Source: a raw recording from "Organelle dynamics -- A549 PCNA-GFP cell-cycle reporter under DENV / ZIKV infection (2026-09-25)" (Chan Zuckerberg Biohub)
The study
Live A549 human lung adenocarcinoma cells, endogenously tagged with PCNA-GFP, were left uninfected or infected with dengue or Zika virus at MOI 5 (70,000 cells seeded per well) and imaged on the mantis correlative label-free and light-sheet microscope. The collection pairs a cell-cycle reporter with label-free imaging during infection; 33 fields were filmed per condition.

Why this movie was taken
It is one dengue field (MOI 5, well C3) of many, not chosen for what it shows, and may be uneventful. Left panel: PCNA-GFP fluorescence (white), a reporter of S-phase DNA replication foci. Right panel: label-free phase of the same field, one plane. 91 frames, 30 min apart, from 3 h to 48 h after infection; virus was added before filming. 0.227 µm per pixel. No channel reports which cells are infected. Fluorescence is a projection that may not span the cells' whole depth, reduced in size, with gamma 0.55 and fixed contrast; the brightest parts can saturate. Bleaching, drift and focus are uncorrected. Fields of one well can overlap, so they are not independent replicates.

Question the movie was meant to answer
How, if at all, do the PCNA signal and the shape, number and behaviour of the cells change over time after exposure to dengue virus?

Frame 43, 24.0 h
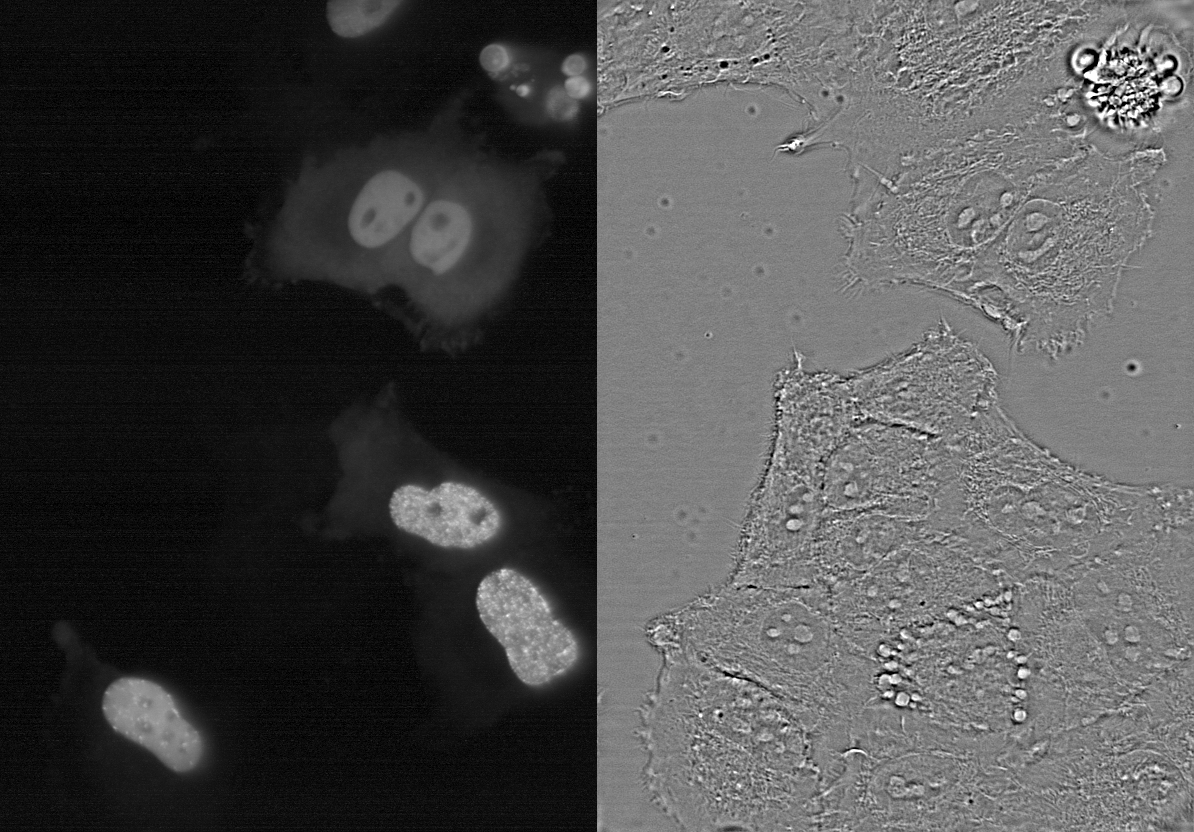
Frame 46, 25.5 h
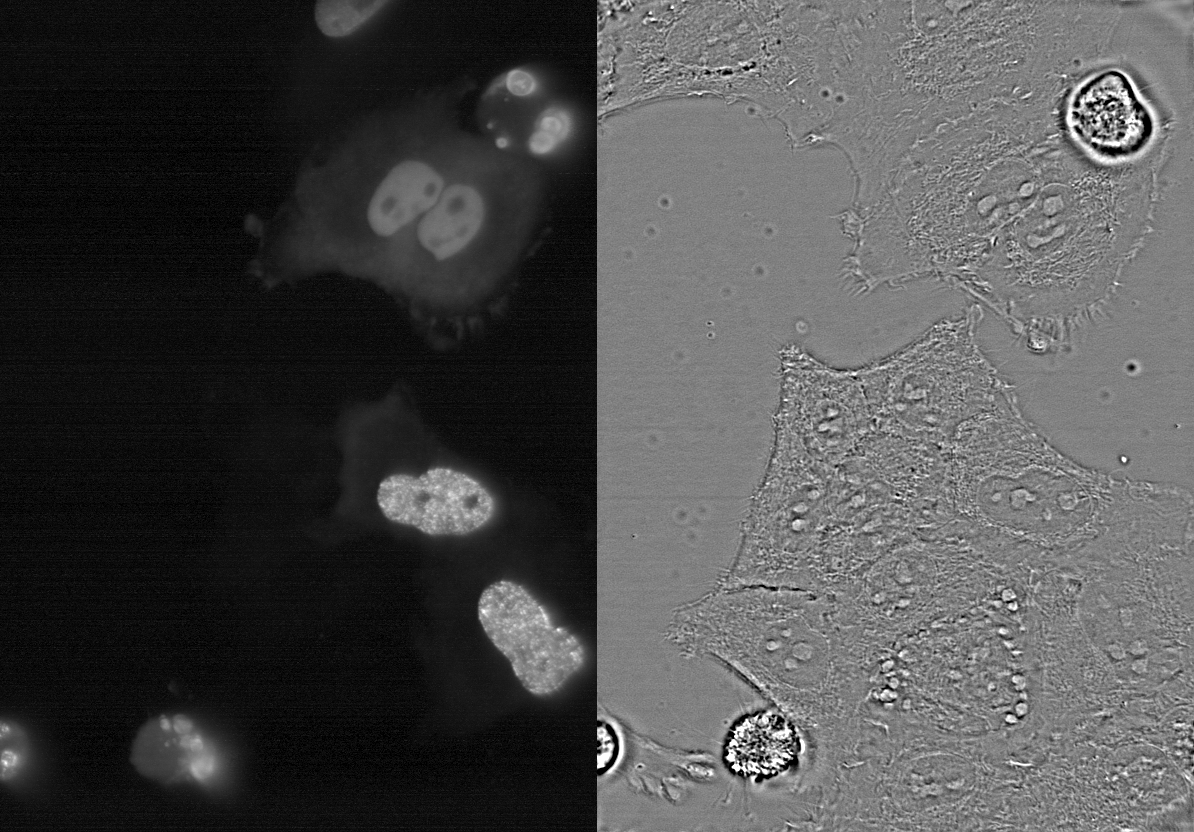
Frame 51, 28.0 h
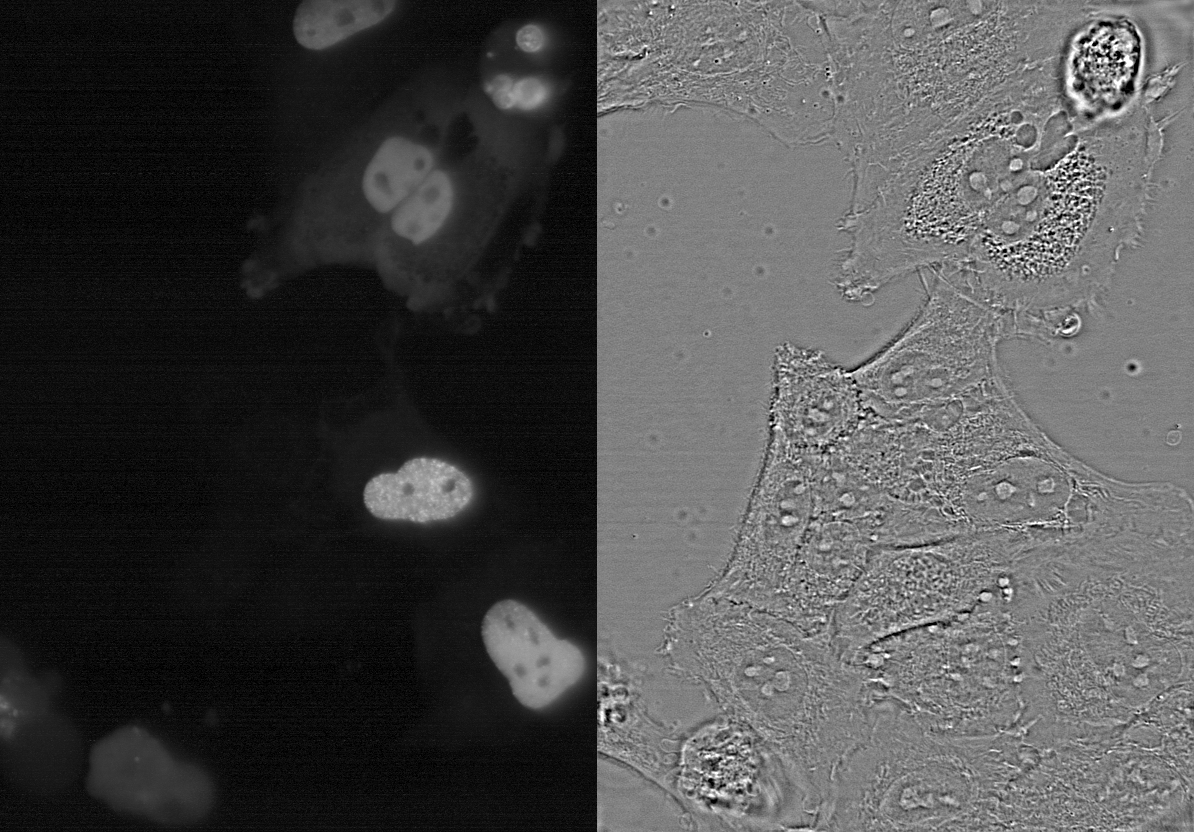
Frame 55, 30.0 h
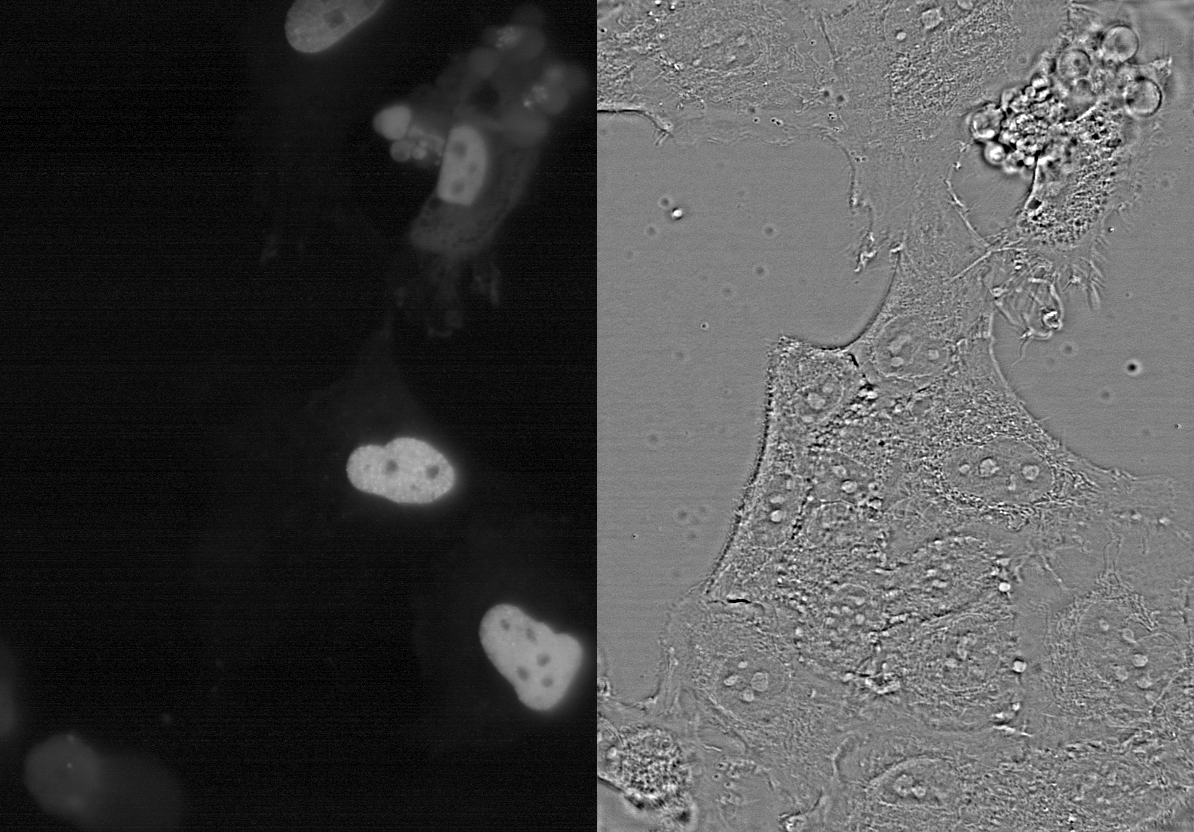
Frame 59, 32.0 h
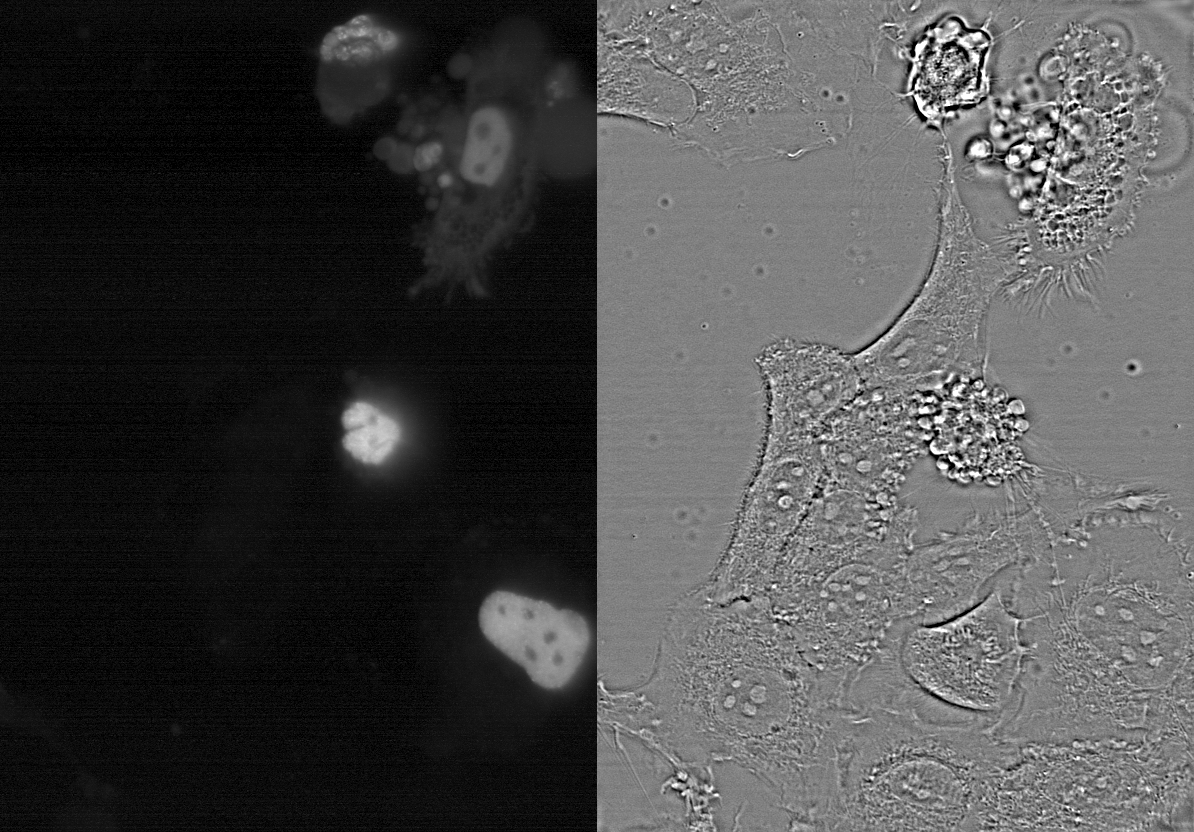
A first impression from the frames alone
Two cells about 6.5 h apart in S phase lose their PCNA foci in nearly the same window, neither passing through the usual few-large-foci stage. Seen: the two cells entered S near 10.5 h and 17 h. At 26 h both nuclei carry clear foci. By 27-27.5 h the right-edge nucleus is smooth and its neighbour has only a weak mesh, which fades to near-smooth by about 29 h. The upper cell (8 h), upper neighbour (13 h) and lower island cell (19.5-20 h) all showed large, bright late foci before ending S. Known: late-replicating heterochromatin normally gives fewer, larger foci. Inference: the notes call this G2 entry, but forks may have been shut down or unloaded early, leaving under-replicated nuclei that look like G2 until they die at 32 and 36 h. The upper daughters become granular at 26-27 h, so a shared stress is possible. A shared focus shift or a missed late stage could mimic this.

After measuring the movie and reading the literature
Some dengue-exposed cells skip late DNA replication pattern
Five of 12 dengue-exposed lung cells, against 1 of 21 uninfected cells, stopped showing DNA-copying spots without the usual few-large-spots stage, but whether their DNA was left uncopied was not tested, and one of them had spent a full-length 17 hours copying it.

During S phase PCNA gathers at replication sites. In this A549 line the normal ending is striking: foci become fewer, larger and brighter, then vanish within about an hour. In three uninfected movies 20 of 21 scored endings did this.

The two island cells in the dengue movie did not. The right-edge nucleus kept many small foci from 10.5 h to 26.5 h, had a few left at 27 h, and was smooth at 27.5 h. Its neighbour entered S at 17 h, nearly lost its foci at 22.5-23.5 h, regained them by 25.5-26 h, then faded by 29 h. Their late-stage scores, 0.085 and 0.070, lie below 20 of 21 mock values (0.156-0.385); three other cells in the same movie score 0.231-0.293. One nucleus stayed sharp while the other lost foci, so a shared focus shift is excluded. A depth effect on the neighbour alone is not. The observation is confirmed; the two losses differ in form and are only loosely simultaneous.

The interpretation was not tested where it matters: there is no infection marker, DNA content, EdU or raw stack. For the right-edge nucleus early shutdown is not supported, because its S phase lasted 16.5-17 h. It resembles HeLa cells in low-dose hydroxyurea, which lose the mid and late patterns yet finish S (PMC3447815), the nearest paper. The neighbour fits replication stress better, since PCNA leaves and rejoins replication sites when nucleotides are removed and restored (PMC11765805).

Over all endings, 5 of 12 dengue against 1 of 21 mock lack the late stage (p=0.016). Without the two cells that raised the question it is 3 of 10 (p=0.087), so independent support is suggestive only.

Nuclear PCNA rose late in S in 17 of 18 mock cells. Of endings after 22 h, it was flat or falling in all 5 measurable dengue cells and rising in all 12 mock cells, a split noticed afterwards. But 0205 track 4 had flat PCNA and a normal late stage, and the mock exception had rising PCNA and none, so PCNA supply does not fully explain the pattern. Dengue-induced translation arrest in A549, with its trigger peaking at 24 h (PMC10653888), is a plausible untested cause.

The claim covers 12 endings in one dengue well, scored unblinded from projections. Nothing shows that DNA was left uncopied or that the missing stage caused death; cells with normal late stages died too. What remains new is a known stress pattern seen in a dengue-exposed well, worth a blind count over all fields.

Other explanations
1. Slow but completed replication with dispersed late foci (about 25%; likeliest for main 2). For: 16.5-17 h S, a 1 h ending with residual foci at f49, and hydroxyurea-treated HeLa cells behave this way (PMC3447815). Against: does not explain main 1's fade and recovery.
2. Cell-to-cell variation, unusual nuclei or stress unrelated to virus (about 20%). For: one mock exception with a lobed nucleus; p=0.087 without trigger cells; one well; main 2's nucleus is large (about 7,000 px at S end; mock mostly about 5,000, up to about 6,900). Against: 20/21 mock normal.
3. Projection, slab or focus (about 4%). A fixed slab could miss or blur foci in one nucleus, and dengue cells could sit at a different height (untested). Against: the neighbouring nucleus stays sharp, nucleoli remain visible, and loss lasts hours. Size reduction, gamma and contrast are the same for mock and dengue; clipping lowers p99 in bright mock nuclei, so it works against the difference seen.
4. Late stage shorter than 30 min missed (about 1%). In mock it lasts several frames.
5. A shared signal ending S in both cells: not supported. Two loose endings within ~2 h are unremarkable, and main 2 did not change during main 1's dip.

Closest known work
- Nearest: PMC3447815 (opened). Endogenous PCNA in HeLa; low-dose hydroxyurea abolishes mid and late S patterns, S takes 16-20 h against about 8 h, yet finishes. Same: missing late pattern, and main 2's long S. Differs: drug, no virus; main 1's fade and recovery not described; control late foci there are small and peripheral. Left as new: seeing this in cells of a dengue-exposed well, if it holds up.
- PMC11765805 (opened). PCNA leaves foci within minutes of hydroxyurea and returns on washout. Same: reversible loss in one S phase. Differs: acute high-dose drug.
- PMC10653888 (opened). DENV4 in A549 causes PKR-dependent translation arrest; p-eIF2alpha peaks at 24 h. Same cell line and timing. Differs: in the passages read, no PCNA or DNA replication imaging.
- PMC9093132 (opened at passages). Zika in neural progenitors: DNA damage, no ATM/ATR activation, unscheduled mitosis. Differs: virus and cell type; in the passages read, no live PCNA.
- Hammack 2019, PMC6798117 (could not be opened). Cited in PMC9093132 as Zika inducing a DNA damage response in neural progenitors; it may bear on S phase, contents not checked.
- PMC3164731 (opening only). Dengue capsid binds core histones and inhibits nucleosome formation.
- PMC3966871 (search result only). Dengue A549 proteome; not checked for PCNA.

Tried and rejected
- Peak p99 as the late-stage score: depressed in bright mock nuclei by clipping (up to 23% of pixels saturated); replaced with foci area fraction.
- Shared focus shift: rejected by edge sharpness and the neighbouring nucleus.
- Early truncation by S length: rejected for main 2.
- PCNA accumulation as a marker of a missing late stage: rejected, see the counter-examples under best explanation. Mock other7 track 5 also falls (0.92), and over S as a whole the presumed Zika track 2 rises (1.38) despite a low late score. Main 2's total rises until about 21.5 h and falls afterwards; bleaching is uncorrected.
- Totals are unreliable for nuclei leaving the frame or mis-segmented (0205 track 6; main 4; presumed Zika track 0).
- The automatic S-start detector fails for cells with dips or cells entering the field (it gives 5 h for main 1); main 1 was read from its trace.
- A check printed no numbers (probably timed out); rerun as a check. The Zika movie could not be opened.
- End frames were chosen by eye, not blinded.
- Changed from my first version: the mock count for rising PCNA was wrong (15 of 16); it is 17 of 18.

